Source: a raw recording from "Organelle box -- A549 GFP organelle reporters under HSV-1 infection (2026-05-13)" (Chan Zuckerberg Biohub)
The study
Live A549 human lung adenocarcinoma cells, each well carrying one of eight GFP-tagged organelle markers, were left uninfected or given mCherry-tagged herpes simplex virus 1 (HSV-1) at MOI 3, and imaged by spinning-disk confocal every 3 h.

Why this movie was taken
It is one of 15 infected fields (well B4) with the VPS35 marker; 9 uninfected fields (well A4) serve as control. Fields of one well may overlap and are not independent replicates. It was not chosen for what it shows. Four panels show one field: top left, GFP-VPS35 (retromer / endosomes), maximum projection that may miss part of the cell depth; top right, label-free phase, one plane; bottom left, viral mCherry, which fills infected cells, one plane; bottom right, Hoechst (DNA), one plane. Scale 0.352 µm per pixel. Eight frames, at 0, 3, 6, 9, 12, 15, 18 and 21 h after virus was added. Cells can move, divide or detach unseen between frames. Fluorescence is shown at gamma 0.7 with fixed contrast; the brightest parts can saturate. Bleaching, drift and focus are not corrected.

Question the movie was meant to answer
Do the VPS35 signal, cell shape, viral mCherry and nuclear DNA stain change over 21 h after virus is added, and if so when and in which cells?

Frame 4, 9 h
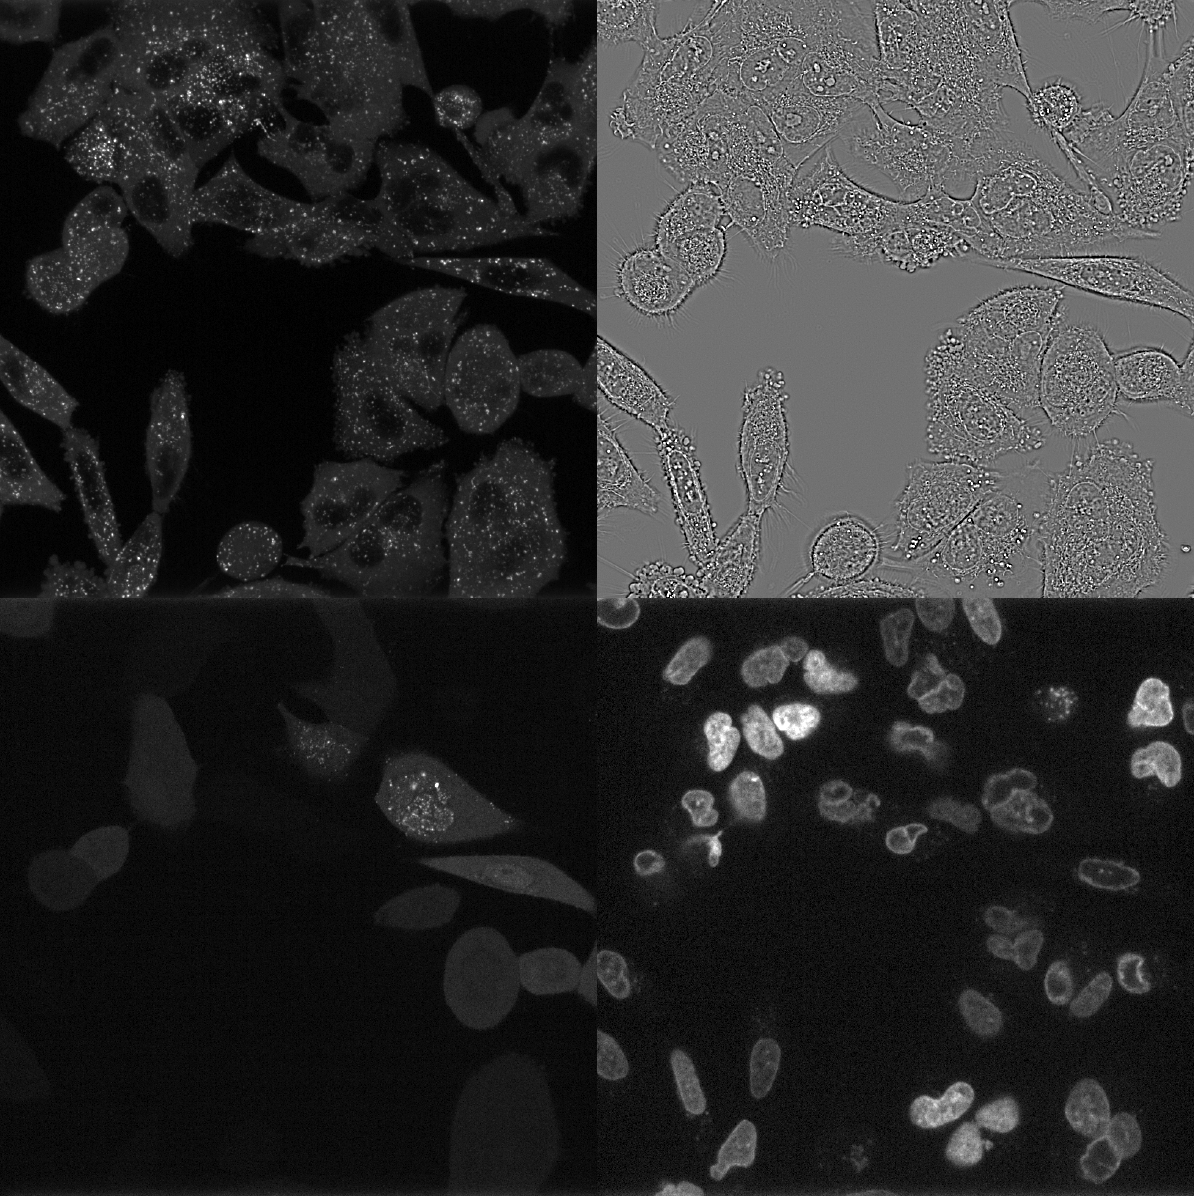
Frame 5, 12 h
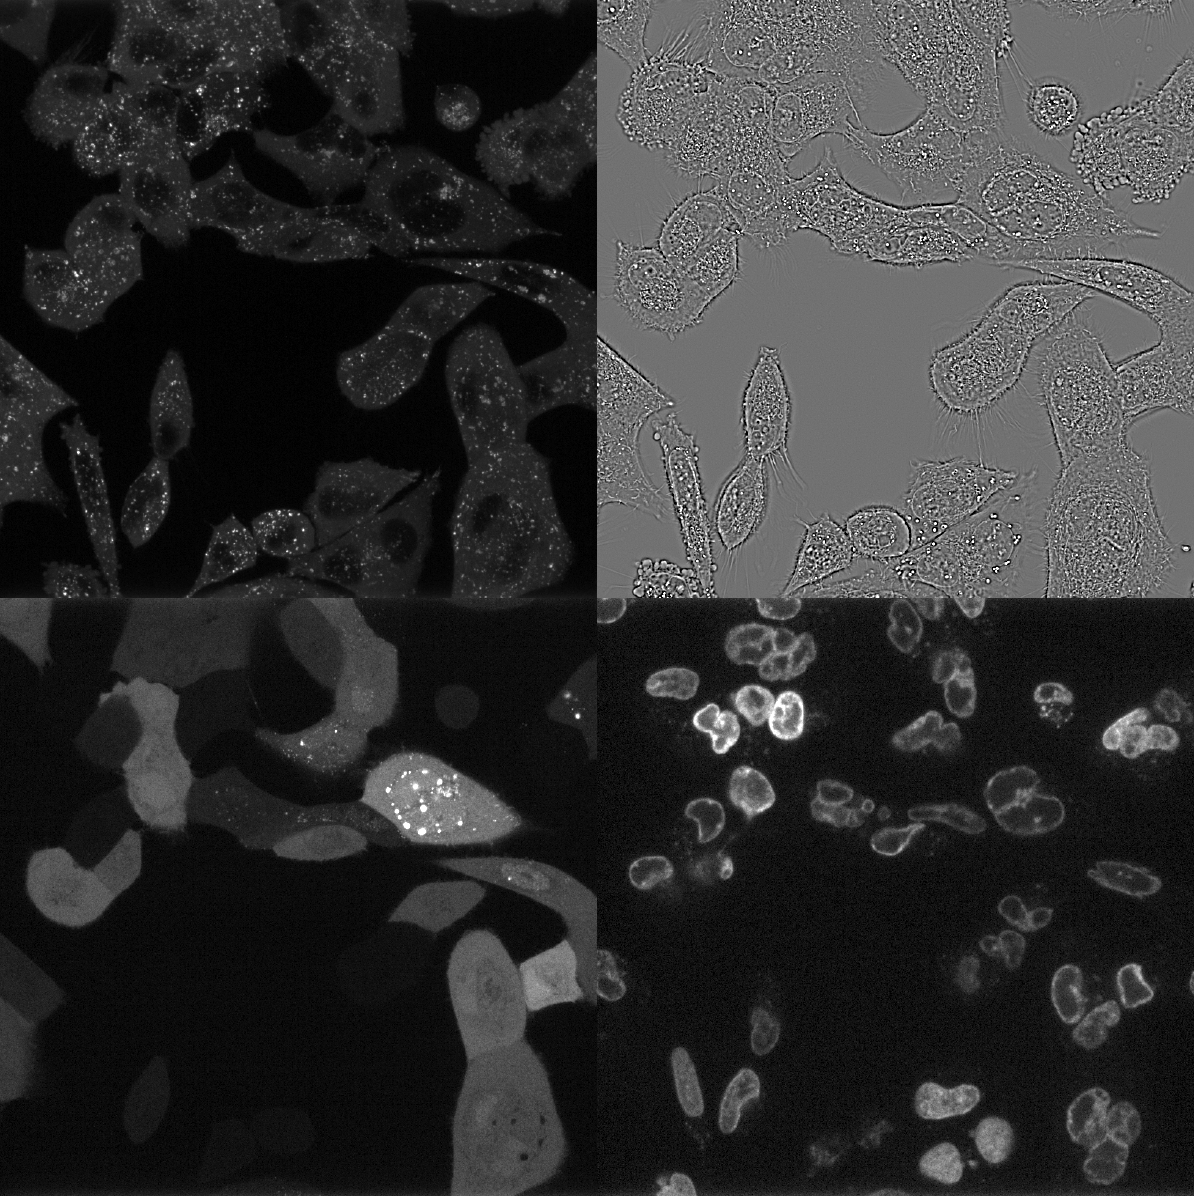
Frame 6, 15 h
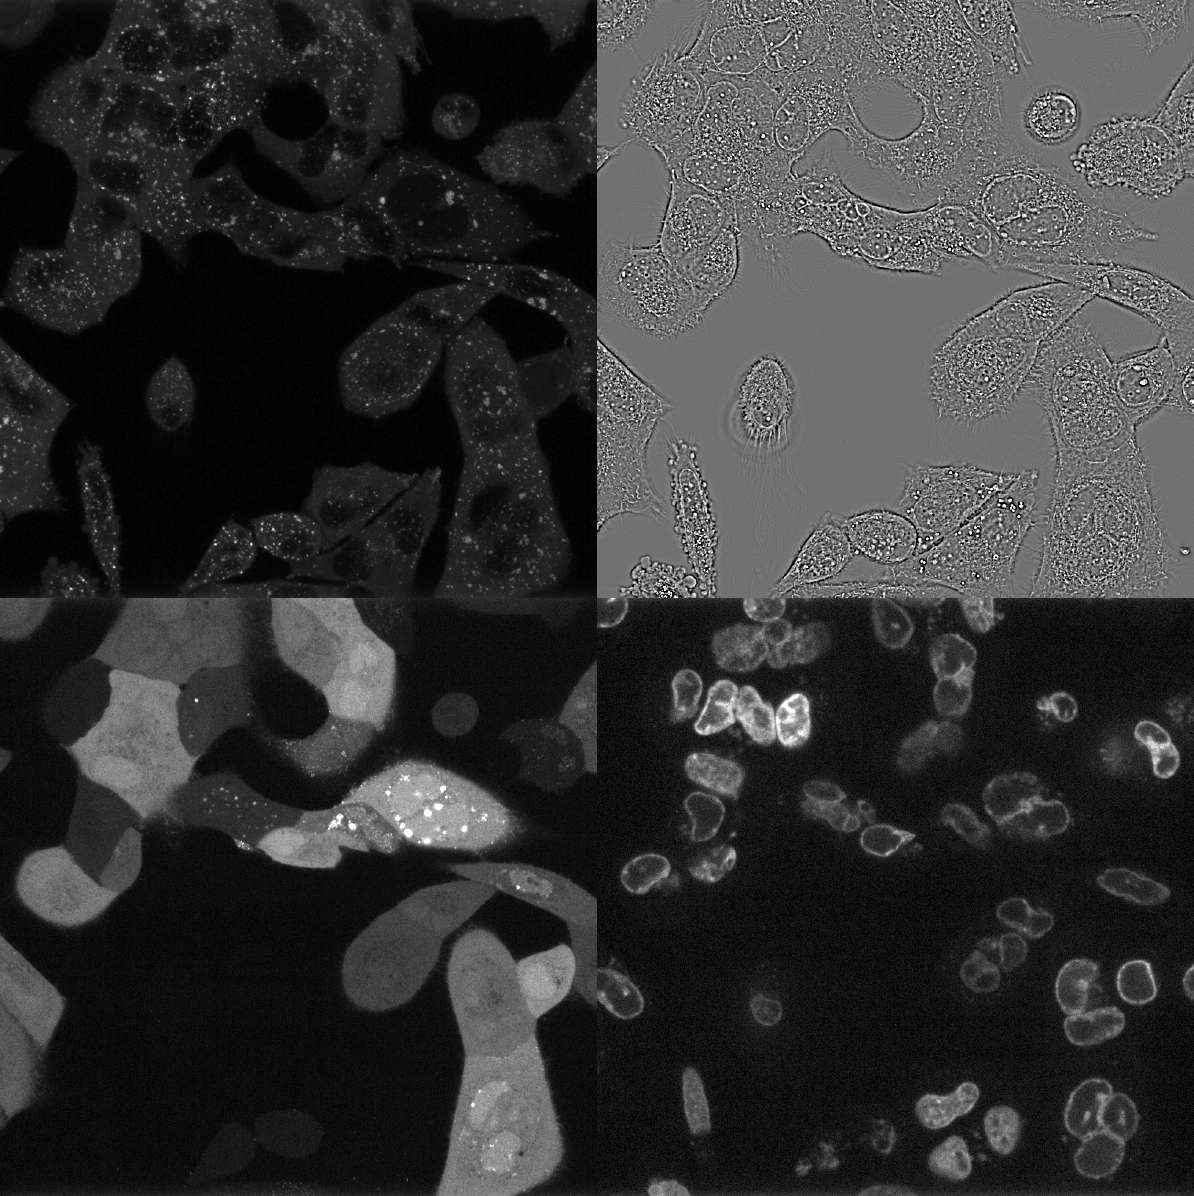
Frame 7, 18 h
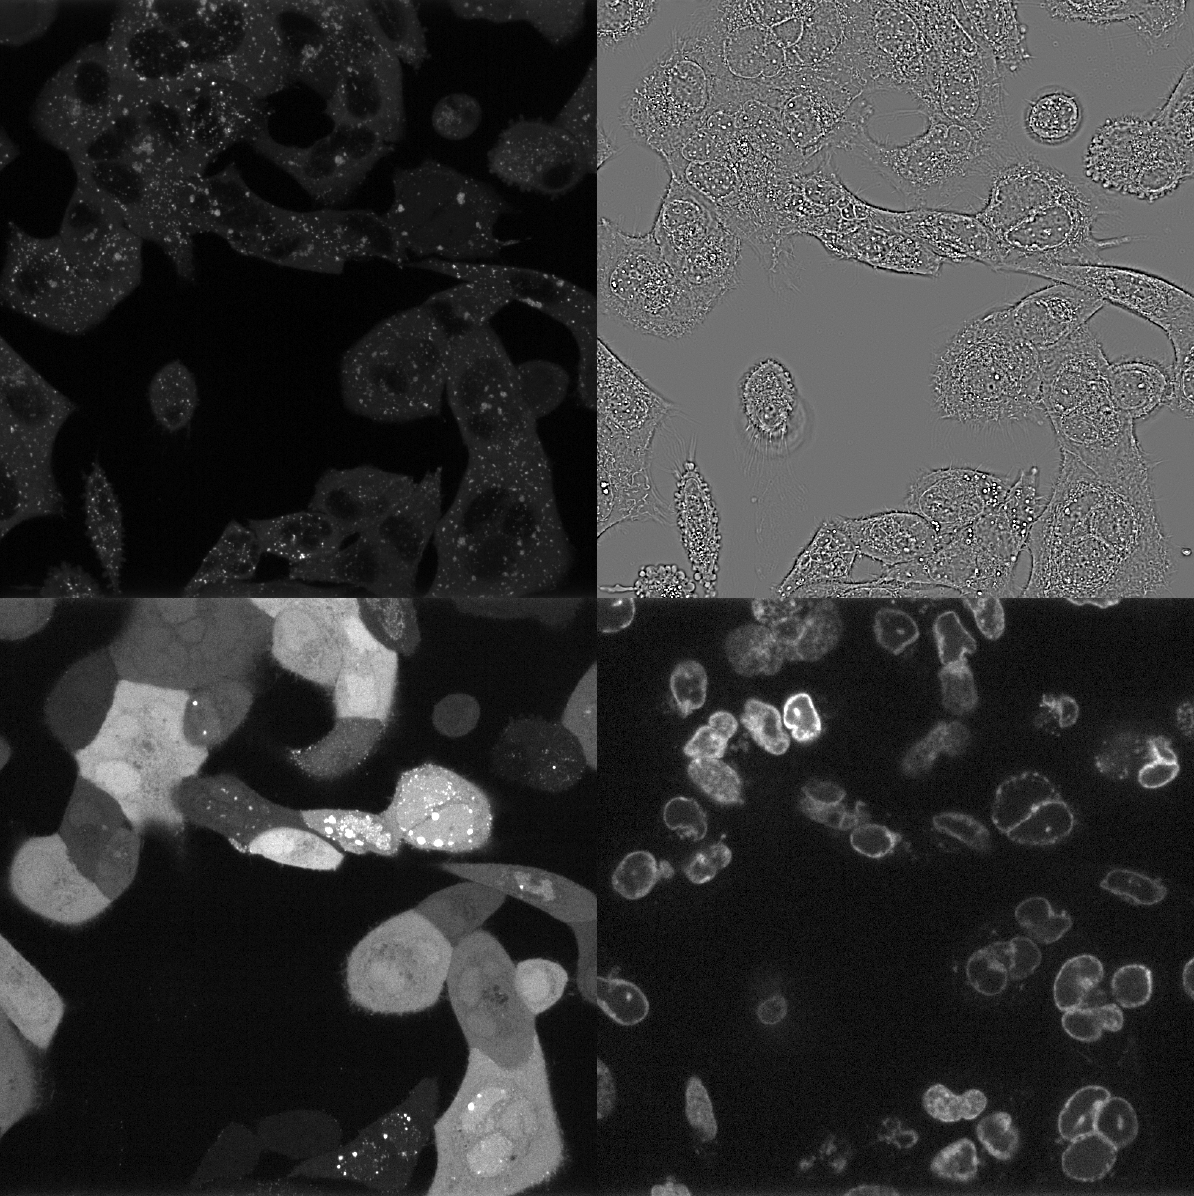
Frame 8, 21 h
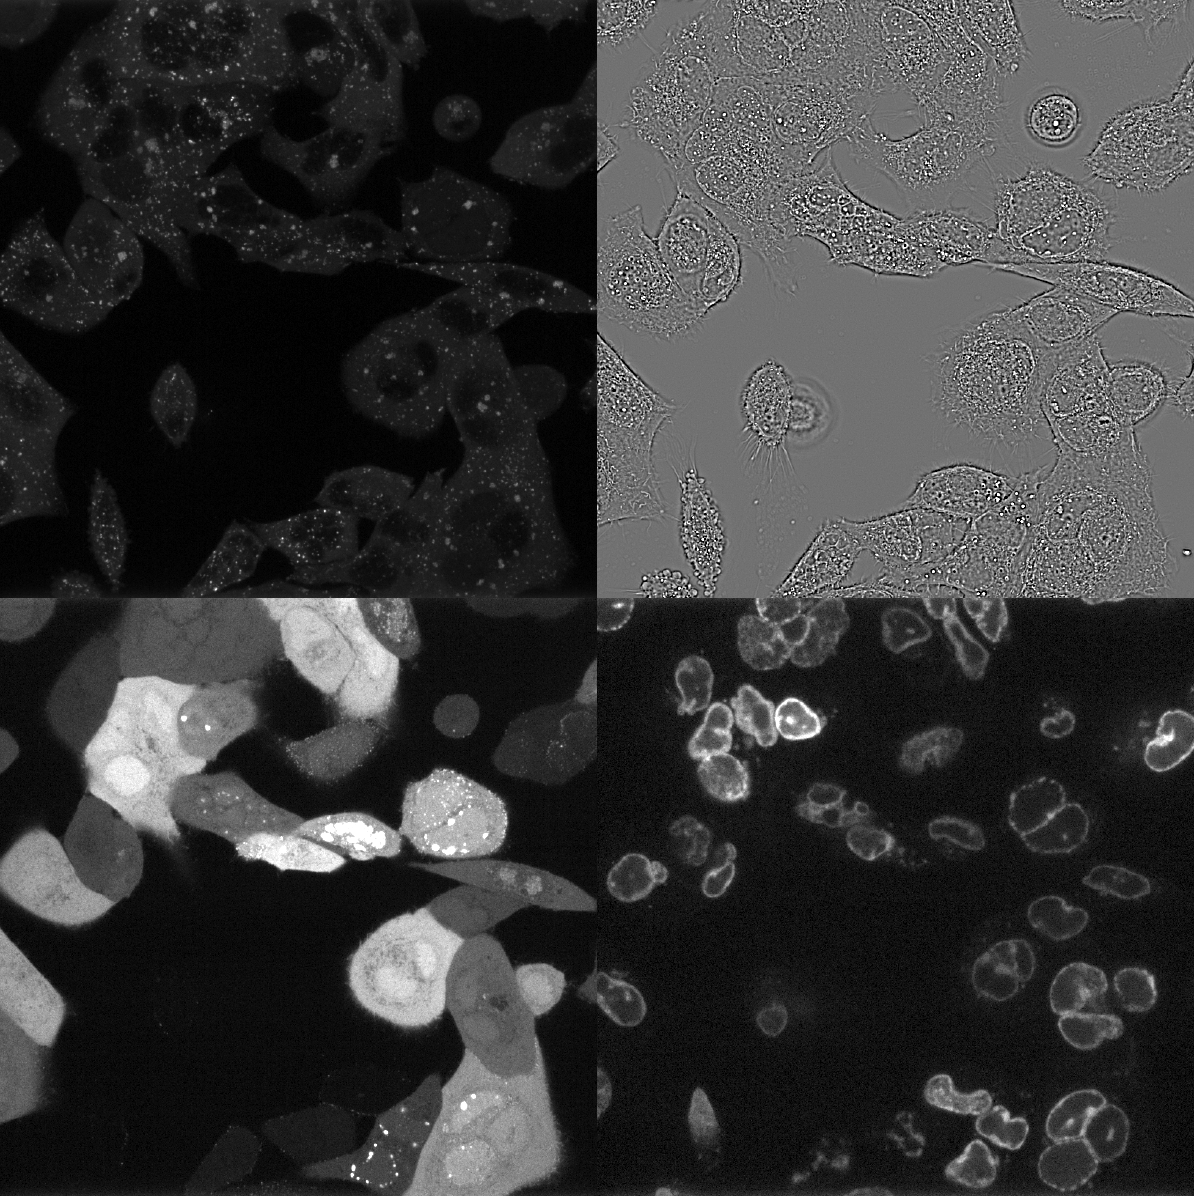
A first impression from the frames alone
Viral mCherry assemblies coarsen from fine puncta to globules, and a near-continuous mass forms in the neighbour. Seen: the brightest cell goes from many fine puncta (9 h) to fewer large globules (12-15 h), which lie mostly at the cell margin and nuclear borders by 18-21 h. The adjoining cell has a few globules at 15 h, many at 18 h and a near-continuous bright mass at 21 h. Fewer and larger bodies suggest coalescence or ripening rather than simple addition (inference). They could be capsid or tegument assembly sites, condensates, aggregates, or mCherry in lysosomes. The tag's identity is unknown and saturation exaggerates size.

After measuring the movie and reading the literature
Viral red bodies gain light in infected nuclei
In five of five hand-picked herpes-infected cells or nuclei the red viral label gathered into bright bodies that gained light over three hours, but only two showed a lasting fall in number with larger bodies, so merging is not shown and the pattern resembles known clumping of tagged viral proteins.

Tests that would settle this cannot be run: fusion needs minutes-scale 3D imaging, and the tag needs naming or staining. What follows is what one plane every 3 h can show.

Capsid proteins of HSV-1 that carry a fluorescent tag are known to clump in the nucleus. In the bright cell, mCherry peaks over the nuclei fall from 53 to 27 between 9 and 12 h and then to 15 by 21 h at one cut; a looser cut rises again after 15 h. Median body size is greater at 12-15 h only, and clipping spoils later sizes. The large bodies lie in or at the rim of the nucleus at 9-15 h more often than area predicts (12/13, 11/13, 8/10). At 18-21 h the nuclear mask covers most of the cell, so location is uninformative. Small late spots do lie at the cell edge. In the neighbour a bright cluster expands from 15 to 18 h, but 79% of its spot pixels are clipped at 21 h and about half is outside the nucleus; a continuous mass is not established.

Fewer bodies need not mean merging. I measured five nuclei or cells, picked by eye, in four fields. Excess light rose over the first 3 h in 5 of 5, but only 2 of 5 showed a lasting fall in number with larger median size; one fell then rebounded, one was stable, and one rose from 14 to 38. Light rising while number varies favours accumulation, though overall expression rises too. Part of the main cell's arrangement persists: 9 of 16 bodies match from 12 to 15 h against 4.7 by rotation; the 9-12 h match is borderline.

Could imaging make this? Blur alone loses light, unlike the data. A shift of optical plane remains a serious cause of the 9-12 h fall: Hoechst changes from filled to rim, and the reverse appearance accompanies more puncta in field_B_4_2. The mCherry is not a projection or average.

Nuclear bodies occur in 3 of 3 other infected fields, none in the 1 control opened, and 52-74% of infected nuclei per field are not punctate. All infected fields share one well.

The record names no tag and has no paper. The nearest opened result is PMC3432071, where tagged VP26 forms assemblon-like nuclear aggregates as infection proceeds. I put growing aggregates of that kind at about 55%, by resemblance. What is left as new is a live example in A549 cells, not a mechanism. The patchiness of body-forming cells is significant in 1 of 4 fields and confounded.

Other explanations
1) Different optical section at 9 and 12 h, about 30% as a major cause of the apparent fall in number (can act together with the main explanation). For: the main nuclei's Hoechst changes from filled to rim (rim/core 0.99 to 1.46); in field_B_4_2 fine puncta rise (14 to 38 peaks) when the nucleus looks filled. Against: viral chromatin margination can also cause this. Single-plane data cannot decide.
2) Defocus alone, under 10%: blurring the 9 h frame cuts peaks 53 to 22 but excess light 109 to 54, whereas the real light rises.
3) Coalescence or ripening, about 20% as a main process: peaks halve in the main cell at 9-12 h. Against: 2 of 5 show a lasting fall, light increases in 5 of 5, no fusion is seen.
4) Saturation: major for late size and the neighbour's mass (79-90% of spot pixels clipped at 21 h), not for 9 h (1%).
5) Lysosome or endosome mCherry: under 10% for large 9-15 h nuclear bodies; open for the neighbour's non-nuclear half and a 12 h juxtanuclear cluster over VPS35.
6) Cytoplasmic assembly or virions: possible for small late spots, untested.

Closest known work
Nearest opened: PMC3432071 (passages read). Same: fluorescent HSV-1, nuclear aggregates whose tendency depends on tag, cell type and progression of infection; assemblon-like, with assemblons described from 6 h and prominent at 16 h; large ones occasionally look made of smaller entities. Differs: tag is VP26 and antibodies/EM were used. Left as new: only these live A549 time courses with an unnamed tag.
PMC4664988 (passages read): review; assemblons as dead-end capsid-protein aggregates, mCherry-VP26 tested in pseudorabies virus at 6 h. Differs: virus and single time.
PMC12262588 (passages read): HSV-1 replication compartments and synthetic condensates coalesce. Same: nuclear coarsening; differs: markers.
PMC8123221, PMC7948757, PMC6570482 (abstracts or openings only): ICP4 condensates; reporter staging; single-cell heterogeneity. None opened.

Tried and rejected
A check returned nothing and a check measured the wrong panel (VPS35) and stopped early; both are discarded and replaced by a check. The first report's punctate range of 28-74% was wrong: it is 26-48%. Against the reading: area-weighted size falls with time; looser counts rise after 15 h; median size falls at 18-21 h; the lower-threshold detector gives 31-38 hits in blank frames, so its counts are not relied on; a dim, partly empty box used as diffuse control gives 13-26 peaks at 12 h. Hoechst rim/core is often undefined and confounded with margination. At a cut of 0.8 the main bodies vanish at 18-21 h through clipping.

